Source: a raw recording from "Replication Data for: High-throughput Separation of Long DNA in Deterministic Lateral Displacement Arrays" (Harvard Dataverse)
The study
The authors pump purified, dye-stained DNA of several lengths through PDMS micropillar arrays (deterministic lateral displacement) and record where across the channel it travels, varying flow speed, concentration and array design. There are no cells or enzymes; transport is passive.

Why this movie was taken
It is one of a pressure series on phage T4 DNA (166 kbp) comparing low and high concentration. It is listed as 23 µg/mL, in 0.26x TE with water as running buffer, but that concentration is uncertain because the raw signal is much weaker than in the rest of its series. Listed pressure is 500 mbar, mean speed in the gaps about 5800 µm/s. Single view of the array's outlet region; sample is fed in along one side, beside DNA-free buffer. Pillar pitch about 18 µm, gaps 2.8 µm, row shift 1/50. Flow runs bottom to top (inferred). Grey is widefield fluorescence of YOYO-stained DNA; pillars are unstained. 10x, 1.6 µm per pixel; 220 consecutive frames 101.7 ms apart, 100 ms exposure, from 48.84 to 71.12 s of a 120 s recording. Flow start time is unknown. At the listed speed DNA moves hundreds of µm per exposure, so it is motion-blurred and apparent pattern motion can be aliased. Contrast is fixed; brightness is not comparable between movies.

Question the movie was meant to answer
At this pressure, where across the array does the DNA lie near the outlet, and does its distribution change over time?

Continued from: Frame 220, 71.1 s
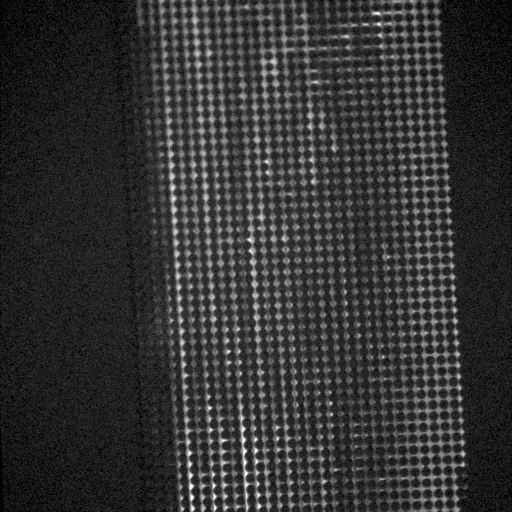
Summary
Pressure drives T4 DNA coils through a pillar array where bumping competes with weaving. Strong shear in the gaps should stretch the coils, making their effective size, and hence their path, uncertain. From 48.8 to 71.1 s, DNA filled about 27 of the array's 30 lanes, from the wall that is probably the feed side to within about three lanes of the opposite edge, toward which the columns lean.

The steady part and the fluctuating part of the band differ. Wall-side lanes varied by only about 3%, beyond a lastingly poorer strip, while lanes near the buffer border varied by about 23%. There dense loads formed at the border (54.9, 62.0 s) or deeper (57.2, 68.8 s). Loads entered upstream, advanced about 16 rows per exposure (near 2.9 mm/s) and stayed in one tilted lane across the view, for about 35 rows. Weaving coils should mostly have slipped into the next lane over that distance, so this favours bumping, unless local flow follows the columns. The border swung about one column either side of its mean, its swings also carried downstream, without net drift. Sideways bridges near the outlet and snagged spots persisted. Loads in neighbouring lanes rose and fell almost independently, which speaks against pulses of the whole feed; uneven lane-by-lane supply or elastic stress remains possible.

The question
The movie answers this largely. Near the outlet, DNA spans nearly the whole array. On average it is dense from the border inward, with upstream its highest peak in the second lane of the band; it thins to a minimum about eighteen lanes inside the border and rises again toward the feed-side wall. Much DNA thus lies where displaced coils should, but a share remains at the wall, probably little displaced. In companion recordings placed by the same lattice tilt, concentrated T4 DNA at 50 mbar lies mainly on the displaced side, whereas dilute DNA at 1000 mbar stays in the feed-side half; buffers also differ, so pressure alone is not isolated. The distribution fluctuates within tenths of a second but shows no trend over 22 s: a dense edge lane at 54.9 and 62.0 s, streams at the edge and about four lanes deeper at 64.4 s, more distributed streams at 71.1 s. Without an inlet view, the movie cannot show how far DNA was displaced. Its uncertain concentration prevents a firm concentration comparison, and long exposures hide individual paths.

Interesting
1. DNA loads reach the outlet successively, each in its own tilted lane, so lane choice is set upstream. Elastic crossflow or uneven supply could set it. Published DNA waves in pillar arrays used λ DNA at about four times its overlap concentration (PMC10893274); whether this sample is that crowded is uncertain. Confidence: high for carried-in loads and lane-keeping, moderate for bumping, low for cause. Test: image inlet and outlet with short exposures at several dilutions, adding passive tracers; tracers too small to be bumped should change lanes where DNA does not, and uneven DNA supply should leave tracer paths steady.

2. Sideways bridges around a DNA-poor pocket persist near the outlet while their strands change. A local clog or altered pillars may divert flow and stretch DNA across it. Confidence: high for persistence, low for cause. Test: image the pillars, map flow with small beads, then flush and reload.

3. Some fixed mid-band spots trail DNA downstream, probably tethered strands extended by flow. They could seed clogs or disturb lanes. Confidence: moderate. Test: stop flow to see whether strands recoil while remaining attached, then apply DNase in a compatible buffer and check whether nearby streams change.

